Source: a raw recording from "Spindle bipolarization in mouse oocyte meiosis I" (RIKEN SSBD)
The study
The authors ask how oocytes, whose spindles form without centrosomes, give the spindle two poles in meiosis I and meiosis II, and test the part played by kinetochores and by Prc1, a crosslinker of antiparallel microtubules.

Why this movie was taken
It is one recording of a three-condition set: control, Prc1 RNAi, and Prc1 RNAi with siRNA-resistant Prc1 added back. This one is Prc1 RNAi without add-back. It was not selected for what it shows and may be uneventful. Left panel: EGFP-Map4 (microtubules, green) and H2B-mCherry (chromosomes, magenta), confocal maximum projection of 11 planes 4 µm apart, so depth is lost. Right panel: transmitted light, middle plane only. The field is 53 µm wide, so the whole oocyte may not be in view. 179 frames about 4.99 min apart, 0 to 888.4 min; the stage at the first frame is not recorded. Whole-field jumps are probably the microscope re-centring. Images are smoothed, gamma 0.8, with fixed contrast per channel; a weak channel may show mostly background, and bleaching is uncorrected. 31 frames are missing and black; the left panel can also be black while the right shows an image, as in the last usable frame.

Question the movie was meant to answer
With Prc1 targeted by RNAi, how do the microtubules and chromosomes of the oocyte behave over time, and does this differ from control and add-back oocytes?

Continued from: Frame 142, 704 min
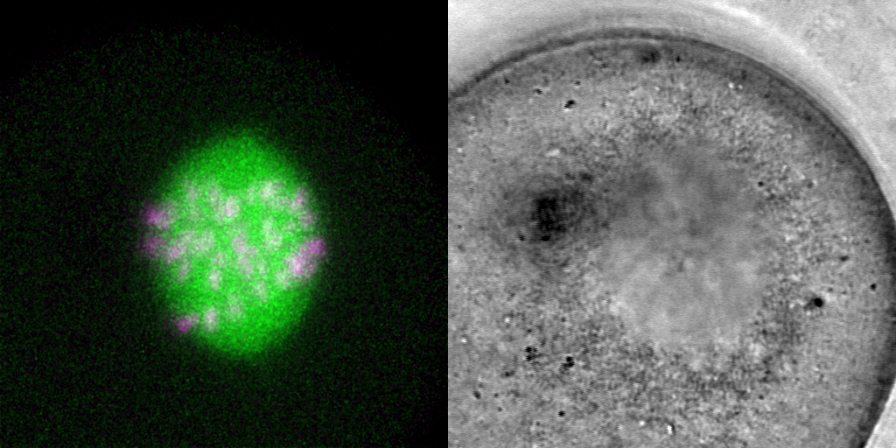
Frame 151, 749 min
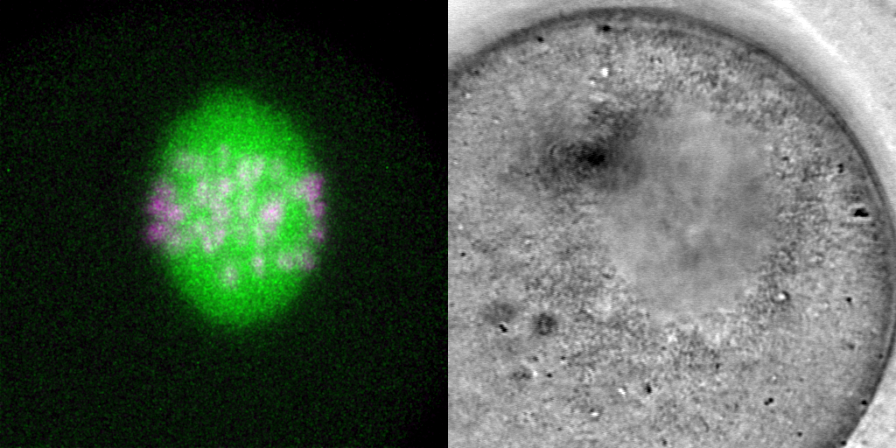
The oocyte is turning its shared meiosis II microtubule mass into a more clearly two-ended body, with the chromosomes gathered into a firmer belt around its middle. The straggler near one end joins the belt between 709 and 729 min, probably by moving along microtubules through its kinetochores or being pushed by chromokinesins.

Map4 is about 25.5 µm long from 724 to 734 min, then extends to about 27.5 µm by 739 to 749 min at nearly constant width. Motors sliding antiparallel microtubules apart would produce this, as in meiosis I, but the gain is small, and the dark round inclusion shifts about 6 µm relative to the mass, so a changed tilt could contribute.

Chromosome-poor caps now occupy both ends, about 7 and 4 to 6 µm deep. Chromosomes stack on both flanks, as expected for a belt seen edge-on, but still span about 14 µm along the axis. Bipolar sorting thus advances again under Prc1 RNAi, without focused poles or a metaphase plate.

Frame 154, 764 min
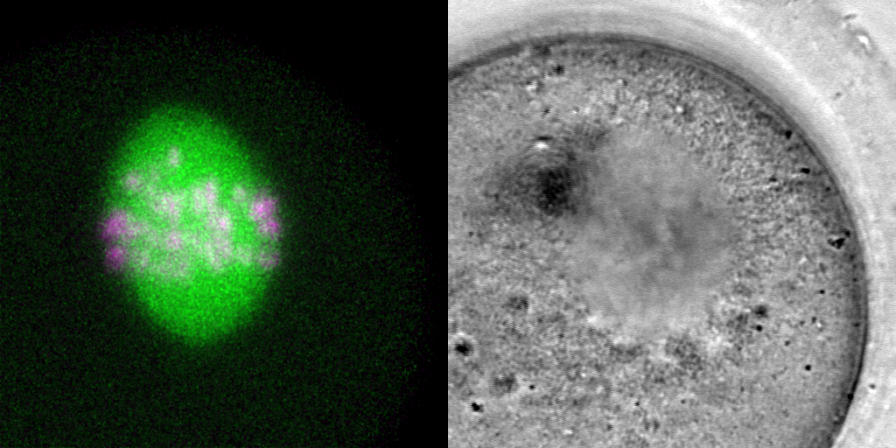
The oocyte is centring its chromosomes within an already two-ended meiosis II spindle, rather than building the spindle further. Map4 stays about 28 µm long and 20 µm wide, so the lengthening seen by 749 min does not continue.

Chromosomes that lagged toward the end with the shallower cap move back into the belt, mostly by 759 min, deepening that cap from roughly 4 to 7–8 µm and giving the belt a straighter edge there. The opposite side is less settled: from 759 min one small chromosome lies a few micrometres out toward that end. Without it, the belt spans about 12 µm along the axis. Kinetochores probably drive these uneven movements as they make and correct attachments, with chromokinesins pushing from the poles, though a small tilt could contribute.

Chromosomes still protrude beyond both flanks, and the ends remain broad. Under Prc1 RNAi the caps are now more balanced, but there is no metaphase plate.

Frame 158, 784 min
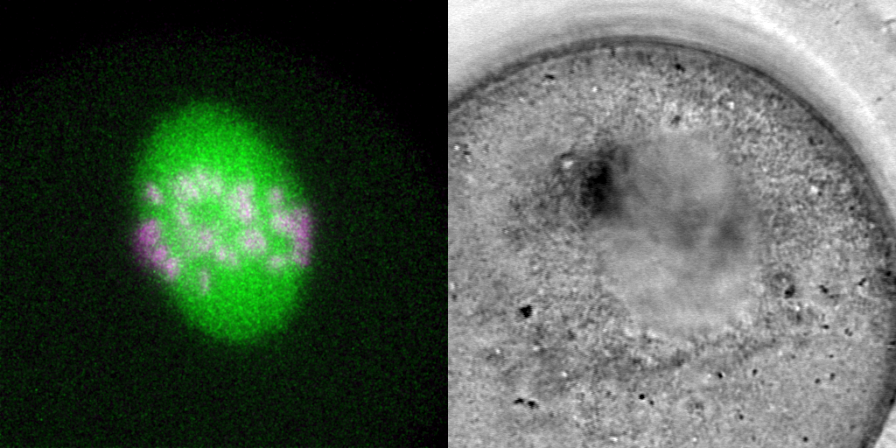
The oocyte keeps its meiosis II spindle at a near-constant size while individual chromosomes continue to move along it, so this is still prometaphase-like correction rather than progress to a plate. The chromosome that lay out toward one end at 764 min is still there at 774 min, is closer to the belt by 779 min, and by 784 min is no longer separate from it. As it returns, another small chromosome stands out toward the opposite end at 779 and 784 min, elongated along the spindle axis. Kinetochores are probably gaining, losing and correcting attachments, with chromokinesins pushing strays back.

The belt, leaving out this straggler, still spans about 12 µm along the axis, so the exchange brings little net alignment. Chromosomes gather more tightly on both flanks, but they remain at or beyond the edge of the Map4 mass. Map4 stays about 29 µm long, with broad ends. No chromatids have visibly separated under Prc1 RNAi.

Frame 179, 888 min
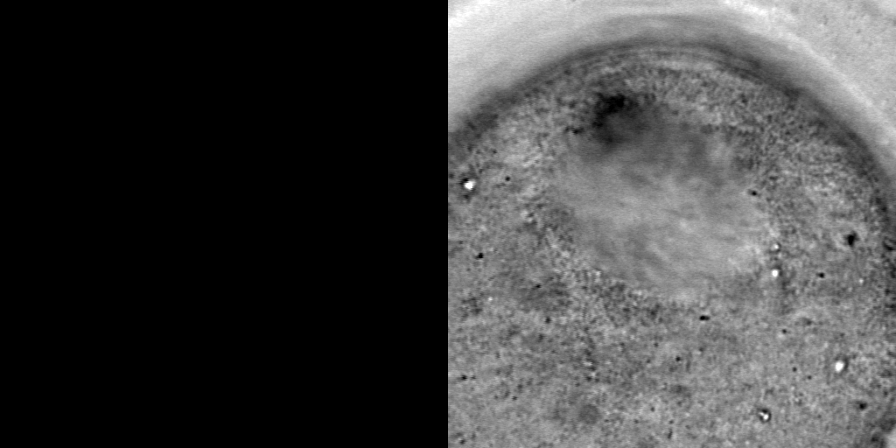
The oocyte stalls in meiosis II: its chromosome belt loosens modestly, then partly tightens again, without ever becoming a plate. H2B-marked chromosomes span about 13.5 µm along the axis from 784 to 809 min, about 15 µm by 838 min and 16.5 µm at 853 to 858 min, then 14.6 µm at 873 min, the last fluorescence image. The Map4 caps thin from about 7.5 to 5.5 to 6 µm and return to about 7 µm. The centring noted at 764 min was therefore only partly stable.

Weak or changing kinetochore attachments could explain this. So could an oblique view of the belt: Map4 keeps its size, about 28 to 29 by 20 µm, but its long axis swings about 24°, and the dark round inclusion shifts about 7 µm around it.

At 873 min the spindle is still broad-ended, with chromosomes at or outside both flanks and no sister separation. At 888 min only transmitted light remains: it shows a granule-poor zone with the inclusion, and no furrow or polar body in view, but chromosome state is unknown. Under Prc1 RNAi this oocyte built two-ended spindles in both divisions but apparently failed cytokinesis. The single control and add-back oocytes each kept a polar body and formed a narrower meiosis II plate, which fits a Prc1 effect without proving one.

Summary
Mouse oocytes build spindles without centrosomes: microtubules grow around chromosomes, and motors and crosslinkers sort them into two poles. This Prc1-RNAi oocyte broke down its germinal vesicle between 25 and 30 min. By 80 min Map4 filled an apolar ball with bivalents scattered over it. The bivalents formed a belt from about 250 min, and the ball became a broad-ended, barrel-like spindle between 309 and 384 min. The bivalents drew together by about 380 min, then loosened again, and the spindle stayed at the oocyte's centre. Homologues separated between 564 and 569 min. Map4 faded broadly between the sets; the central spindle narrowed to a faint, deep waist by 589 min and then disappeared.

The anaphase spindle moved outward and a dome resembling a forming polar body appeared, then flattened by 624 min, so extrusion probably failed. The outer and inner chromosome sets each organized microtubules, and the two arrays met at 634 min and probably fused by 649 min. The shared mass compacted by 669 min and became two-ended by 749 to 764 min. Its belt loosened a little, or tilted, by 853 min and partly tightened by 873 min. Chromosome state at 888 min is unknown.

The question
The movie, with the one control and one add-back oocyte of the same set, answers the question in part. Differences here are between single oocytes, and residual Prc1 is unknown. Two-ended spindles formed in meiosis I and, in a fused mass, in meiosis II, so this treatment did not abolish bipolarity. It came late: the meiosis I mass reached a length-to-width ratio of 1.4 about 5 hours after envelope breakdown, against about 2.5 hours in the control and within about 1.6 hours in the add-back. This agrees with work showing that kinetochore-recruited PRC1 promotes KIF11-driven bipolarization (PMC12214816). Anaphase came about 90 to 110 min later than in the other two oocytes. Bivalents spanned 9.5 to 14 µm after 400 min, only slightly wider than the control's 8 to 10 µm. The clearest difference is cytokinesis: control and add-back kept a bright midzone and a closed polar body, and this oocyte did neither. Its meiosis II spindle probably carried both chromosome sets, so it is not a clean test of that division.

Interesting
1. Probable cytokinesis failure followed by spindle fusion (574 to 649 min). Map4 between the separating sets fell to about a fifth of its half-spindle level, and the waist lay about 25 µm below the surface, whereas in the other two oocytes a bright waist sat at the neck of the polar body. A weak midzone or a misplaced one could let the furrow regress. I am fairly confident of fusion, less so of its cause. Membrane and actomyosin markers in many oocytes of all three conditions would test it.

2. Anaphase I from a central spindle with a misplaced bivalent (499 to 569 min). The poles were about 20 µm from the cortex, against about 3 and 7 µm in the control and add-back. Movement after anaphase onset can make up for this in other mouse oocytes (PMC6168559), and here it carried one set to the cortex without a completed polar body. The checkpoint may have been satisfied or too weak to wait. Imaging actin, Mad2 and securin would separate these.

3. Unlike arrays around the two sets (609 to 614 min). The outer set organized a bowed array about 30 µm long, the inner a ball about 12 µm wide. The control also built an elongated array in its polar body beside a rounder one in the oocyte, so cortical confinement or local signals are likelier explanations than Prc1 loss. Three-dimensional imaging with cortical actin disruption would test it.

